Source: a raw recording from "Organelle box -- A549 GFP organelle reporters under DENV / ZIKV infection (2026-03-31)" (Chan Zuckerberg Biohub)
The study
Live A549 human lung adenocarcinoma cells, each well carrying one GFP-tagged organelle marker, were filmed every 6 h on a spinning-disk confocal, either uninfected (two replicate wells) or with Dengue or Zika virus. Filming began a few hours after virus was added to the infected wells; no dose is given.

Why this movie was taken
It is one uninfected control field (well B3) of a collection made to follow organelles over time with and without infection; it was not chosen for what it shows. Left: GFP-tagged EEA1, a marker for early endosomes, as a maximum projection that may not span the cells' whole depth, with gamma 0.7 and fixed contrast; the brightest parts can saturate. Right: the same field in label-free phase, one plane. Scale 0.352 µm per pixel, each panel about 210 µm wide. Only 4 frames, at 0, 6, 12 and 18 h after the first, so cells can move, divide or detach unseen between frames. Bleaching, drift and focus are not corrected. There is no nuclear or infection marker.

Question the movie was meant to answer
Without virus, what do the number, brightness and distribution of EEA1-labelled structures, and the cells' shape and number, look like over 18 h, as a baseline for the infected wells?

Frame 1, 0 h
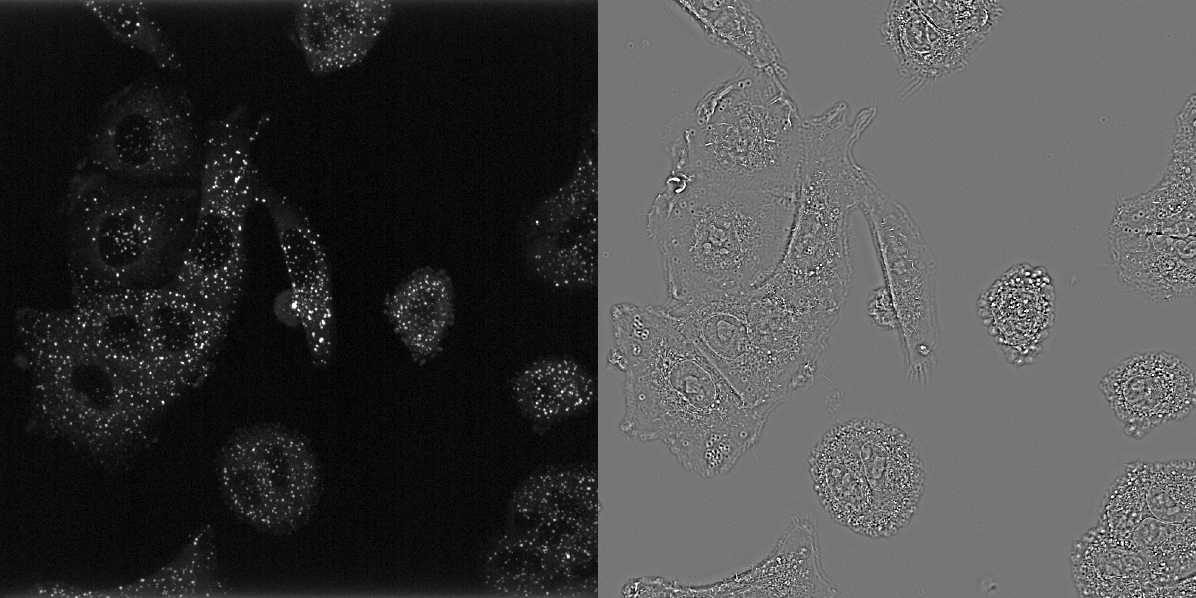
These A549 lung epithelial cells are constantly internalising membrane, receptors and fluid, and EEA1 marks the first sorting station. In other work, EEA1 is recruited from the cytosol by Rab5-GTP and the lipid PI3P (PMC12162657), then tethers incoming vesicles and early endosomes so they can fuse; cargo is recycled or sent on towards lysosomes. Dengue and Zika enter by endocytosis, so this virus-free well asks how much the compartment varies unprovoked.

At the start, the early endosomes are many separate puncta spread through the cytoplasm, about 5 per 100 µm² of cell, with no single perinuclear cluster common to all cells. A fainter haze between them probably reflects cytosolic EEA1, and nuclei stand out as dark ovals because they exclude it; puncta over nuclei likely lie above or below them in the projection.

Cells already differ. The spread, contacting group holds both dim cells with sparse puncta and brighter, densely dotted neighbours, perhaps from unequal expression. A slender cell packs larger, brighter endosomes beyond its nucleus, into the end pointing away from the group, suggesting local clustering or fusion, beside a rounded body with diffuse signal that may be a bleb or an attached fragment. Several isolated cells are compact and granular, one with a knobbly margin, so they may be poorly spread or stressed. A round one holds two nuclei with a partial boundary between them, so it is probably two tightly apposed cells.

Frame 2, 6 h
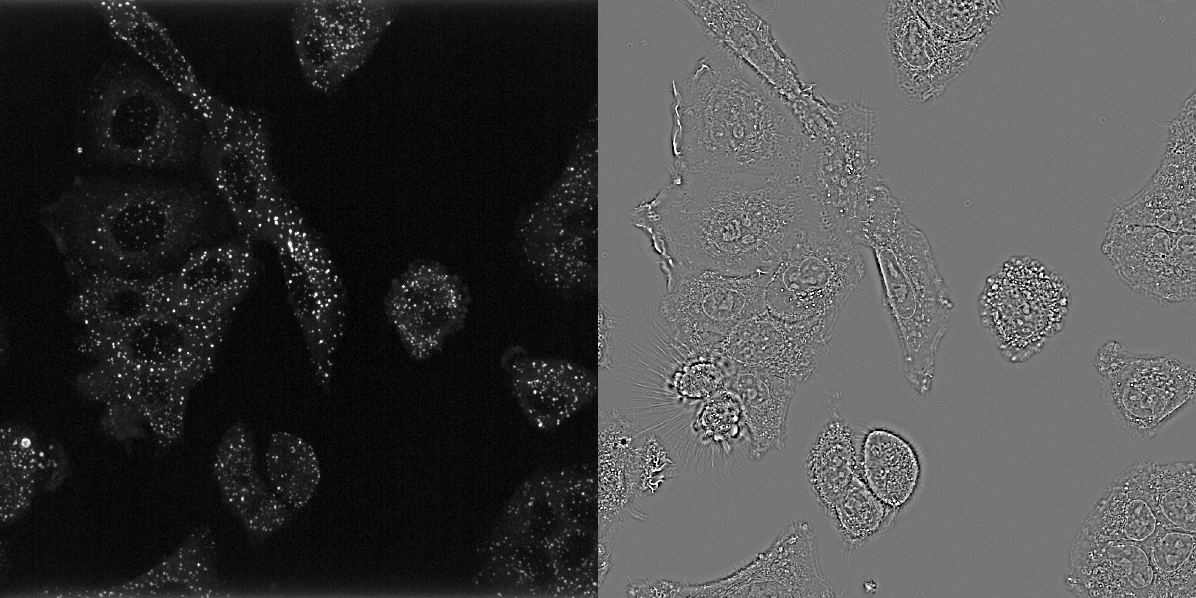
Without virus, the early endosome pool holds its pattern while the cells around it remodel and, probably, divide. Most cells keep scattered EEA1 puncta and the two dim cells stay dim, supporting stable cell-to-cell differences, probably in expression. The slender cell keeps its crowd of bright endosomes but has switched their side: they now lie alongside the nucleus and at the end touching the group, while the free end, which held most of them, is sparse. Its round body is gone. An elongated cell at the field edge has also extended to meet the group.

At the group's lower margin, where a spread cell lay, two refractile, blebbing bodies sit among radiating retraction fibres, with diffuse EEA1 and few puncta. They could be daughters of a recent division or detaching, dying cells, since rounding for either reason leaves such fibres (PMC10165398); the projection may miss their upper parts.

The round two-nucleus body is now three bodies. Two flatter ones share a boundary, as if one cell has divided; the third is smooth and refractile with no clear nuclear outline, probably rounding for mitosis, and keeps its EEA1 puncta.

A cell newly in view carries a ring roughly 2 µm wide, EEA1 coating an enlarged vacuole, perhaps a macropinosome or fused endosome, so swelling alone need not mean infection.

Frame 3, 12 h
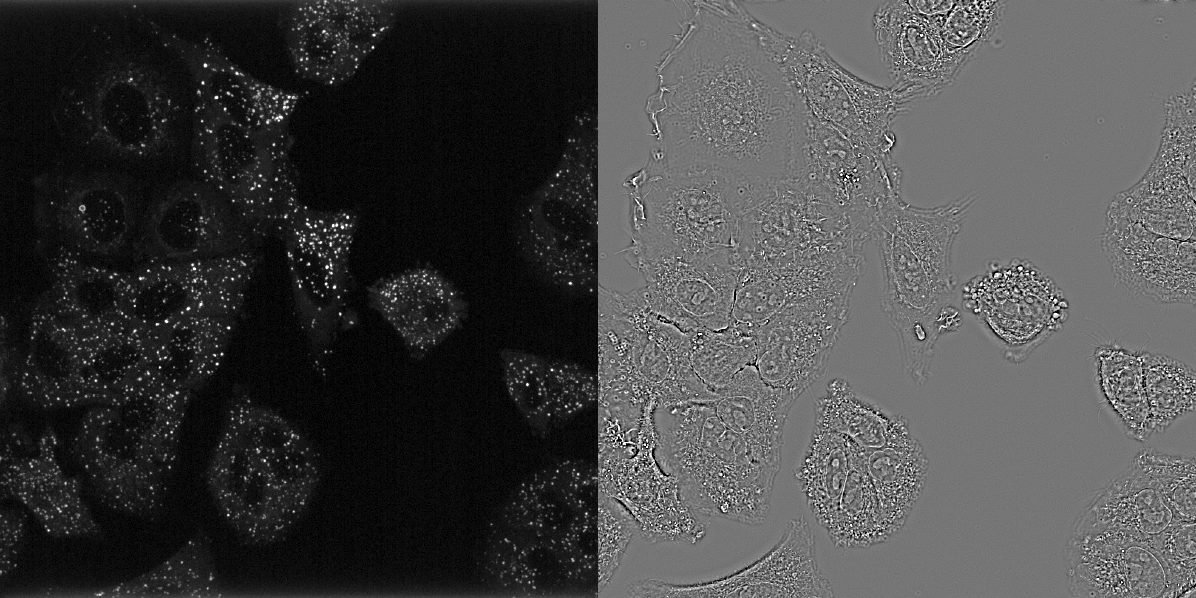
The uninfected cells are proliferating, and apparent daughters keep dispersed early endosomes. Where one large dim cell lay, two smaller dim cells with sparse EEA1 puncta now sit side by side, most simply a division unseen between frames. Their shared dimness strengthens the idea that expression level is inherited. The three-body island has respread into one compact patch with four nuclei, as expected if its refractile member was mitotic. A lone cell that had one nucleus near the field edge is now two bodies with a straight boundary, probably another division, although a neighbour could have moved in. The blebbing refractile pair has gone, and flat, punctate cells with nuclei occupy its place; this favours respreading over death, though the daughters cannot be assigned.

The slender cell has shortened and broadened, and its bright endosomes stay on the group-facing side of the nucleus, leaving the tail sparse. A second elongated cell crowds bright endosomes into one corner, so polarised clustering is not peculiar to one cell and probably follows shape and polarity.

Cells now cover more of the field, yet EEA1 puncta per unit cell area are nearly unchanged, so endosome number keeps pace with cell area.

One dim cell now carries a small EEA1 ring, about 1.4 µm across, so enlarged endosomes recur without virus. The isolated knobbly body still blebs yet keeps its puncta, and now appears to contain at least two nuclei.

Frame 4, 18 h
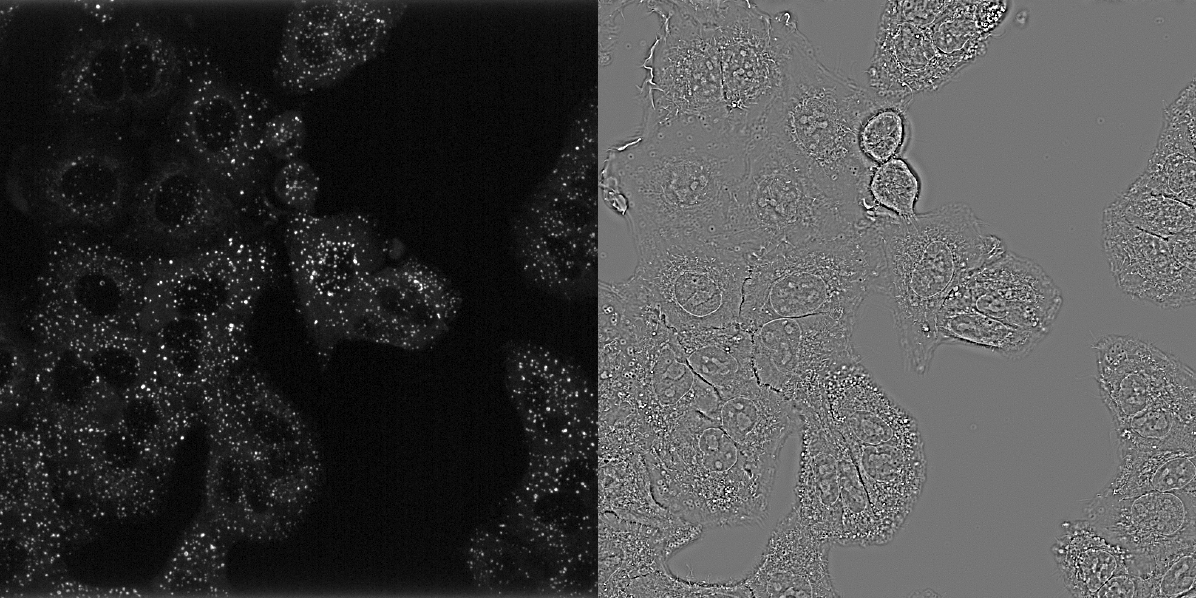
The uninfected cells keep dividing and are knitting into larger sheets, while their early endosomes remain dispersed puncta at about 5 per 100 µm² of cell. The four-nucleus island has joined the main group, and the pair near the field edge has spread against the cells below it.

At the edge of the brightly dotted group, two small refractile rounded cells now touch, probably daughters near the end of division, since both keep discrete EEA1 puncta and only one spread nucleus remains beside them where two lay before; detaching, dying cells are less likely but not excluded. Where the large dim cell lay, two nuclei sit side by side with a boundary between them and equally dim EEA1, probably another division in which expression level was inherited.

The isolated knobbly body has flattened into a smooth-edged patch of at least two nucleated cells, joined to the formerly slender cell. Its blebbing was therefore reversible. The slender cell has spread, and its bright endosomes now surround and overlie the nucleus, again tracking cell shape.

The dim cell's ring is gone, and a small ring appears in a different cell, so enlarged endosomes seem occasional and perhaps transient without virus.

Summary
In other work, Rab5-GTP and PI3P recruit EEA1 to early endosomes (PMC12162657), where it tethers incoming vesicles for fusion before cargo is recycled or degraded. These virus-free A549 cells kept this compartment as scattered puncta for 18 h while they changed shape, apparently divided and joined up. At 0 h, a contacting group with dim and bright members lay among isolated compact cells. An isolated round body went from two nuclei (0 h) to three bodies, one refractile (6 h), to four nuclei (12 h), best explained by two divisions. Two blebbing refractile bodies at the group's margin at 6 h were replaced by flat, punctate cells by 12 h. One large dim cell was apparently replaced by two dim cells by 12 h, and the other held two side-by-side nuclei by 18 h. The slender cell's bright endosomes switched from its free end (0 h) to beside the nucleus and the group-facing side (6 and 12 h), then surrounded the nucleus (18 h). By 18 h, a blebbing island had smoothed and joined its neighbour, and another rounded pair kept distinct puncta.

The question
The movie answers this partly. In all four frames, most cells carry many separate EEA1 puncta, with no lasting collapse or clustering across the population. Detected puncta rose from roughly 960 to 1,400 as cell cover grew from about 42 to 65% of the field, so density stayed at 4.7 to 5.4 per 100 µm² and typical punctum brightness hardly changed. Two other uninfected fields, one from this well and one from the other, gave 5.2 to 6.3 by the same count. Brightness differs strongly between neighbours, and occasional rings appear at 6, 12 and 18 h, so neither feature alone would indicate infection. Cells range from flat to compact, slender, rounded or blebbing, and contacts become more extensive by 18 h. Cell number rises through apparent divisions, and migration across the field edge also contributes. Fixed contrast, saturation, focus, projection depth and overlapping puncta limit the counts and brightness comparisons. Three fields cannot define the normal range.

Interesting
1. Low EEA1 signal appears to be inherited: dim cells seem to give rise to dim pairs (12 and 18 h). This could reflect stable low reporter expression or truly fewer EEA1-positive endosomes; their flatness may also contribute. Confidence is moderate. Track lineages every few minutes, then stain total EEA1 and Rab5 and measure uptake.

2. Bright endosomes in the slender cell changed sides: about 60% of its punctate signal lay beyond the nucleus at the free end at 0 h, and about 10% from 6 h on. A second elongated cell clustered its endosomes in one corner at 12 h. Microtubule motors, which position early endosomes in other cells (PMC7737607), and changing polarity could explain this, though cell thickness may concentrate the signal. Confidence is high for redistribution, low for mechanism. Image microtubules, the Golgi and full cell depth, with brief nocodazole or dynein inhibition.

3. EEA1 rings appeared in different cells, and the dim cell's 12 h ring was absent at 18 h; another field of this well also shows one at 18 h. They could be macropinosomes, which in other cells can carry EEA1 early and late-endosome markers later (PMC4973667), or enlarged fused endosomes. Confidence is moderate that they are vacuoles, low for their origin and fate. Pulse fluorescent dextran with PI3P and LAMP1 markers, imaging every minute, with and without macropinocytosis inhibition.

